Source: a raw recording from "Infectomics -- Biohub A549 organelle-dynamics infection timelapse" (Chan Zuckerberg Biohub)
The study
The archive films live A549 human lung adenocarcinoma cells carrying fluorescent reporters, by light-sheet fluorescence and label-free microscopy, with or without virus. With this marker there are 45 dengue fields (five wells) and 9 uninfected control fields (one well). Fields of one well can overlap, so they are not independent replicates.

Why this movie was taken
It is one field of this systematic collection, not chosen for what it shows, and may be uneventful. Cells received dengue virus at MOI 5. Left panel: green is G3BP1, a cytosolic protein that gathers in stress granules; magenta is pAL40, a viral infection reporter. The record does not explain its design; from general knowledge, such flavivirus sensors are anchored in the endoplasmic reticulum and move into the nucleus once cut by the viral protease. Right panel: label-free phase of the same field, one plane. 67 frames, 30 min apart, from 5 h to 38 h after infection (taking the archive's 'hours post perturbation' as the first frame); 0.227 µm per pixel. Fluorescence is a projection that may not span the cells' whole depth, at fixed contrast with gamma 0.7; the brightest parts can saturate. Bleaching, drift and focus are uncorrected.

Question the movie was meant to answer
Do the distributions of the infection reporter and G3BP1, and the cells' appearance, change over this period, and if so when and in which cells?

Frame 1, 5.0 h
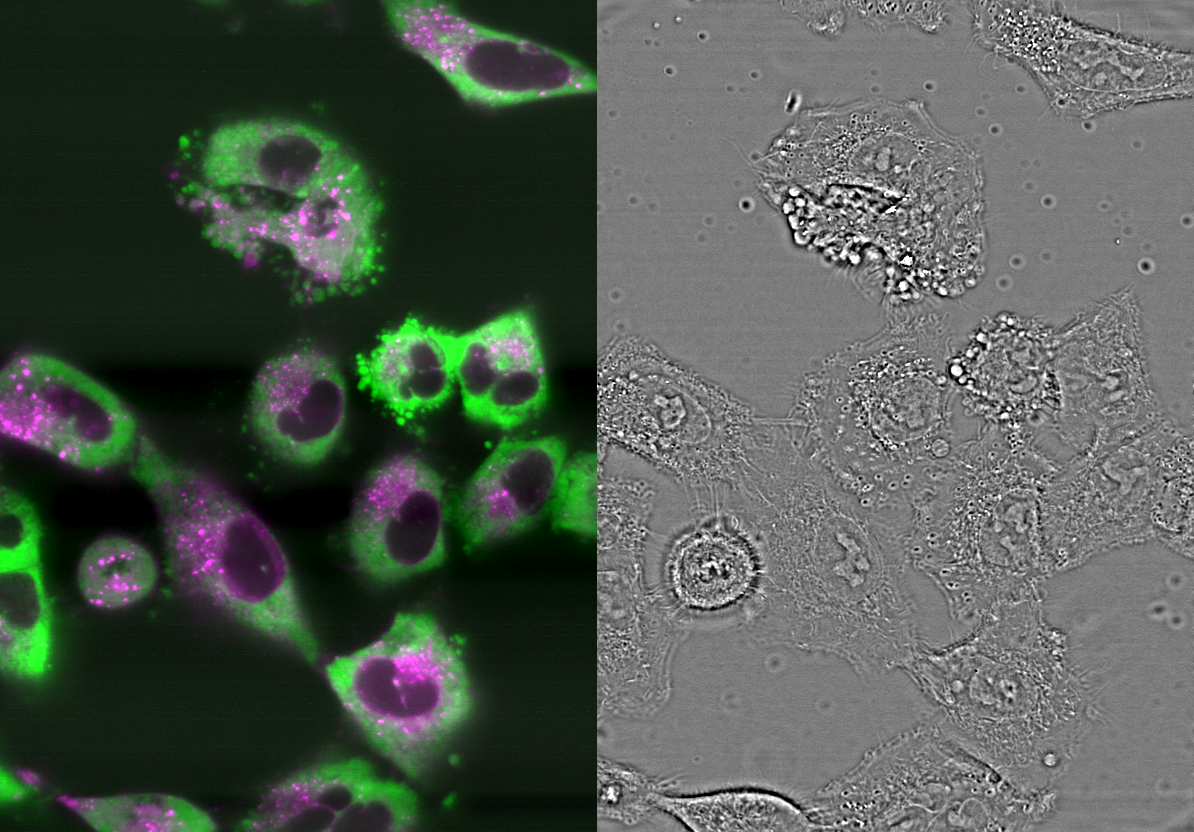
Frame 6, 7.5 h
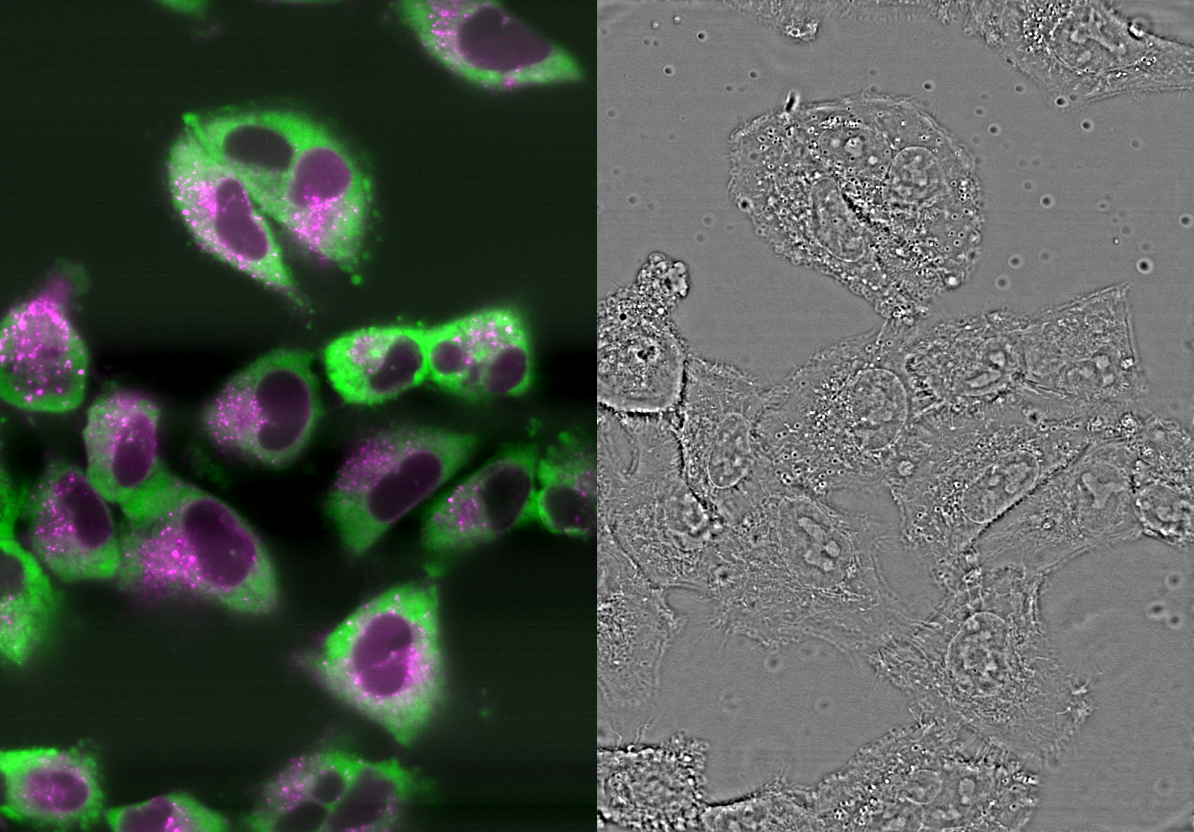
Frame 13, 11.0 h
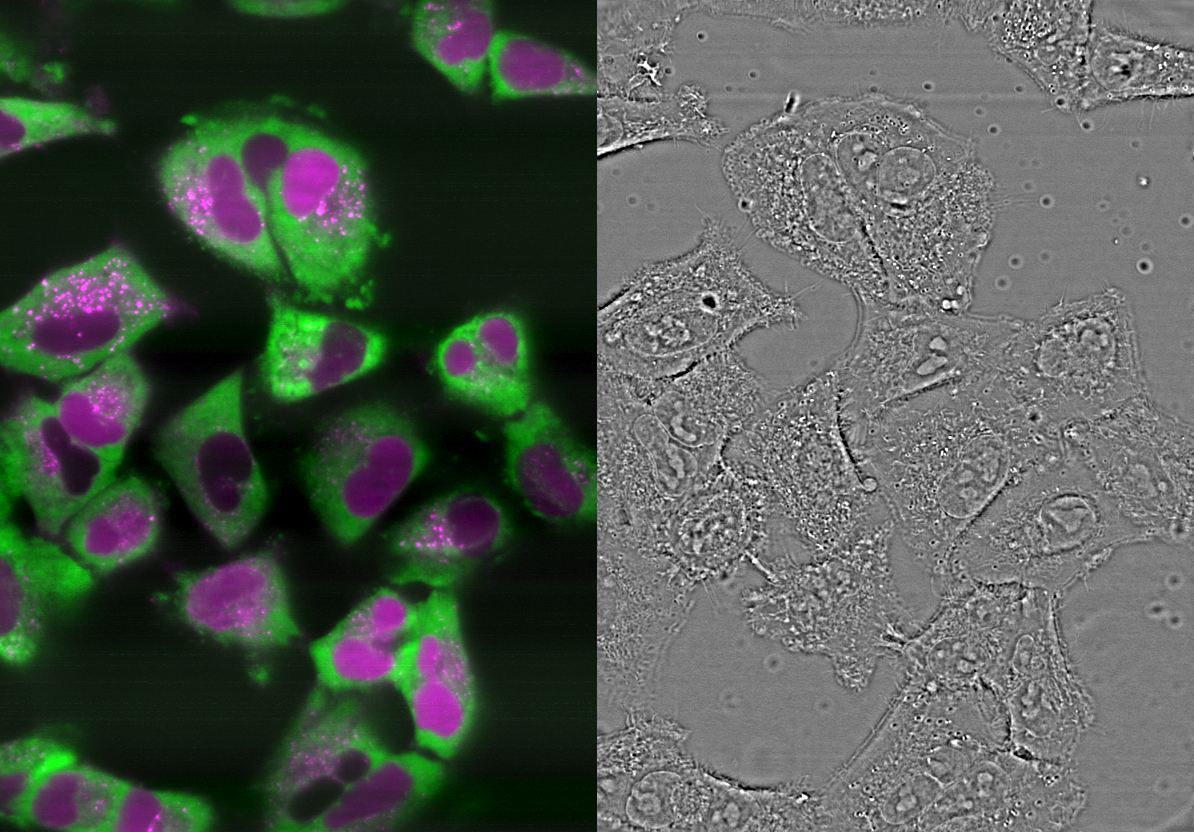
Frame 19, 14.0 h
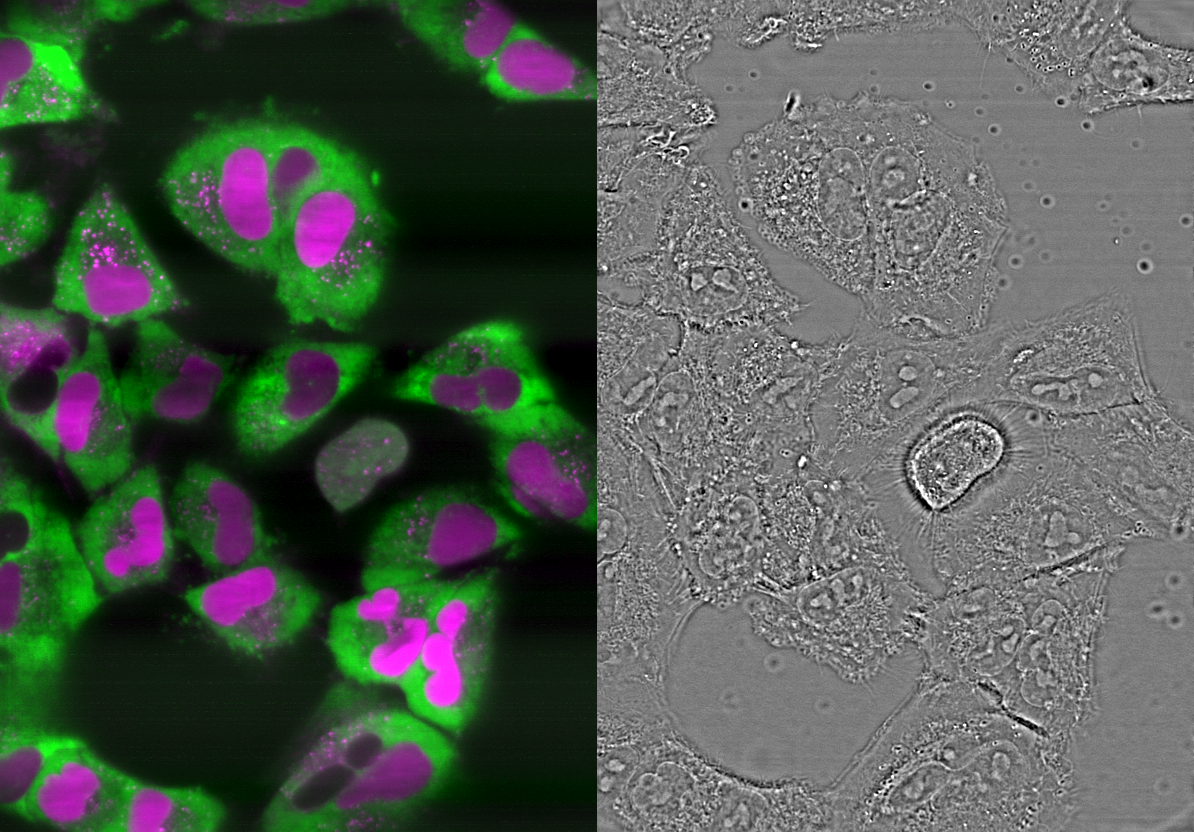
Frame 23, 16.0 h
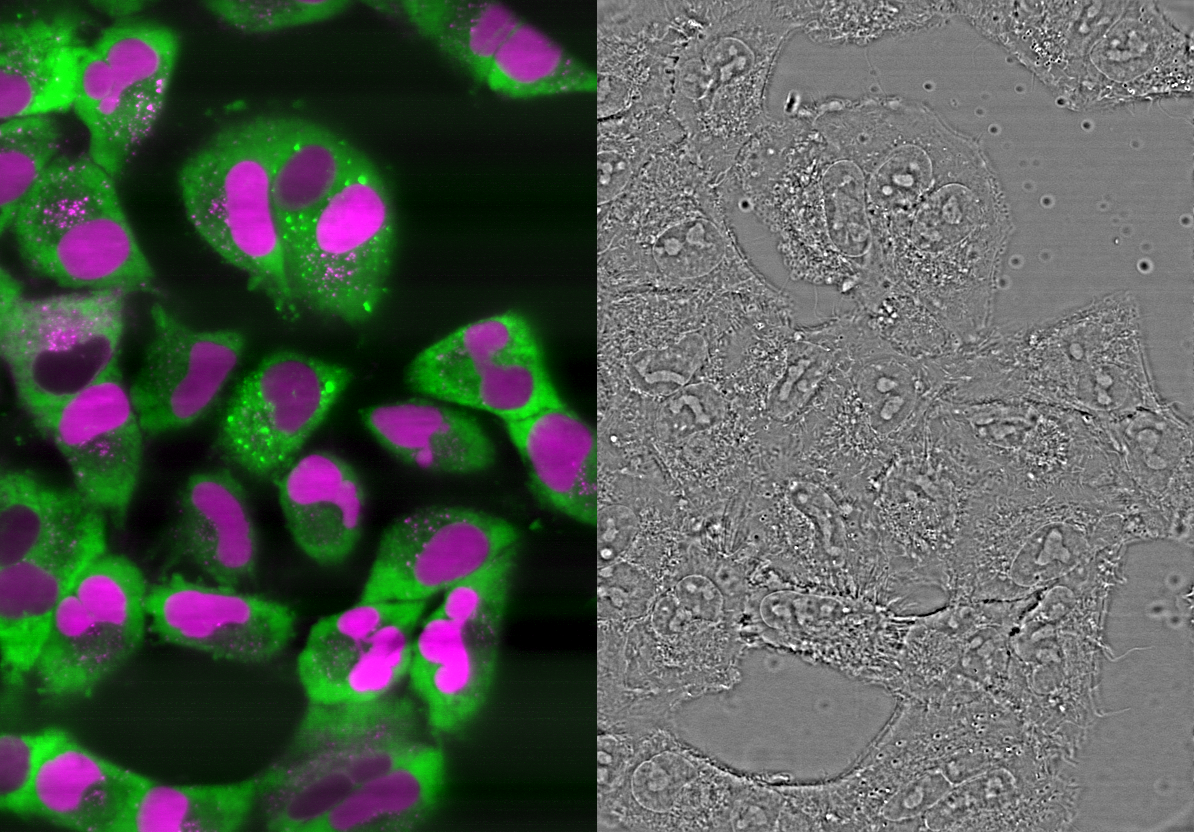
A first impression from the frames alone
Sister cells from one division during the first hours after virus addition seem to take opposite reporter paths for about 15-20 h. Seen: the 5.0 h mitotic cell splits by 5.5 h into two daughters that stay in contact. The upper one shows nuclear pAL40 haze by 6.5-7.5 h and a clearly positive nucleus by 10.5-11 h. The lower one keeps a dark, bilobed nucleus beside pAL40 puncta. From 14 h the only matching candidate is the cell that excludes reporter until its own mitosis at about 27 h, with its bright neighbour still touching it. The notes treat these two only as neighbours. Inference: sisters share reporter copy number, virus dose up to division and neighbourhood, so a 15-20 h difference in apparent cleavage suggests that entering genomes or early replication sites were unequally partitioned, that only one sister was infected after division, or that infection starts stochastically. The main weakness is that the dark cell shifts position between 13 and 14 h, so the lineage link is probable, not certain.

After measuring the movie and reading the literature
Sister cells turn infection-positive about 18 hours apart
In one of eight sister pairs measured after dengue virus was added, one sister showed the infection signal in its nucleus by about 11 hours while the other, touching it, stayed negative until it divided at about 27 hours, after which the signal rose just as fast; why is not known.

What cannot be tested comes first: virus was not labelled, so the cause of the difference described here is inferred. The claim that sisters diverge as a rule was tested and came out against.

Dengue infection is read from a reporter expected to enter the nucleus once the viral protease cuts it. The first reader saw two daughters of one division take opposite paths but doubted the lineage. Frame-by-frame inspection settles that: the cell dividing at 5.0 h gives two daughters that remain in contact, and at 13-14 h the dark nucleus merely slides along its sister.

Seen: in the bright sister nuclear signal climbs from about 0.08 at 7 h to 0.29 at 10.5 h, then stays near 0.6-0.8. In the dark sister it is mostly 0.05-0.16 until mitosis at 27 h, though its cytoplasm carries as much as 0.24; control nuclei span about 0.01-0.10, one 0.23. After mitosis its measured daughter rises from 0.22 to 0.80 in 4 h, as fast as the bright sister had, about 18 h later. The dark sister completed a 22 h cycle; the bright one formed G3BP1 granules, was not seen to divide, and seems to break up at 37 h.

This is 1 of 8 early pairs, in 1 of 5 dengue movies. Of the other seven, five timed pairs differ by 0.25-2 h, one was already positive in both, and one is open-ended at 2 h or more. Unrelated cells differ by a median of 3.25 h, so sisters normally agree. The dark sister was lowest of 20 nuclei in its field at 20 h, but late-dark reporter-positive cells also appear in A3 and B2.

Inferred, about 55%: the dark sister escaped productive infection by the inoculum and was infected at perhaps 18-20 h. Chance allows this (0.7% at a true multiplicity of 5, 8% per daughter after random sharing). A stalled infection, reporter held back until mitosis, and unequal inheritance of genomes (10%) remain open. Against my reading, the clear rise coincides with mitosis; against the mitosis rival, one control division gave no gain. Projection, gamma or saturation could not produce opposite courses in touching, equally well resolved nuclei.

The record has no paper. The nearest paper opened, PMC9640912, gives per-cell dengue reporter timing without sister pairs in the passages read; PMC5826272 shows dengue heterogeneity and bystanders. What is left as new is a single tracked pair. Scoring all 45 fields, with viral RNA staining after tracking, would be the test.

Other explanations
1. Unequal partition of entered genomes or early replication sites at the 5 h division, about 10%. For: timing. Against: no virus label; 7 other early pairs do not show a comparable lag, and the 5 timed ones are closer (0.25-2 h) than unrelated cells (median 3.25 h).
2. Both infected, D stalled by chance, interferon or cell state, then resuming, about 20%. For: onsets vary by hours between cells. Against: flat near-control signal, then a ramp of normal speed; sisters usually agree. Untestable without viral staining.
3. Cut reporter kept out of D's nucleus until mitosis opened the envelope, about 10%. For: the clear rise follows mitosis, and D's cytoplasmic signal increases (0.13 at 13.5-16.5 h to 0.24 at 24 h). Against: B and many interphase cells rise without division; the signal climbs for 4 h after division, rather than jumping; a control division gives no gain (1 division).
4. Reporter absent or uncleavable in D, about 1%: cytoplasm is positive and the measured daughter converts.
5. Tracking error, about 2%.
6. Imaging artefact, about 2%: see tried_and_rejected.

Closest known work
Nearest opened: PMC9640912 (passages read): same kind of reporter (ER-anchored, nuclear once cut by the dengue protease) in U2OS cells; translocation from about 8 h, individual half-maximum times for 23 infected cells, no rise in mock. Left as new here: one tracked sister pair with an 18 h lag, over a longer film. The passages I searched do not mention division or sisters.
PMC5826272 (passages read): dengue in Huh7 at MOI 1 and 10, single-cell sequencing; extreme spread in virus abundance, bystander cells, none uninfected late. Snapshots, no lineage.
PMC11542551 (passages read): A549 clones and adenovirus; susceptibility set by lasting cell state rather than noise. The 5 timed concordant pairs fit shared state; the discordant pair does not; neither tests it.
PMC8402812 (passages read): review of single-cell infection variability, including dengue.
PMC6146703 (abstract only): adenovirus genomes attach to mitotic chromatin and are shared equally; different virus class.
PMC10627821, PMC8100109 (abstracts only): picornavirus replication heterogeneity by live imaging.
No report of dengue reporter onset in sister cells found in my searches.

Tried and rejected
Tracking mistake at 13-14 h: rejected. Projection missing D's nucleus: unlikely, since it is a sharp hole in green as deep as B's (green 0.01-0.05 in both) and appears in phase; a projection can add overlying cytoplasm, which explains small positive values but would not hide a bright nucleus. Saturation, display gamma, bleaching, focus: cannot give opposite courses in two touching cells in the same frames; gamma was undone and the nuclear discs were unsaturated. No averaging or frame skipping was applied: all frames at 30 min were used for the pair; shorter events are invisible. Mitosis alone as trigger: no gain in one control division. Sister divergence as a rule: came out against.
Limits: comparison pairs were seeded by hand at selected frames and crossing times are read to about 0.5 h; some early positions lay outside the check tiles. In the A2 population sample one point missed a cell and two were reporter-poor green cells; these were not counted. First plotting script failed, rerun in a check. My earlier wording that both daughters of D convert is now limited to one measured daughter and one probable one.

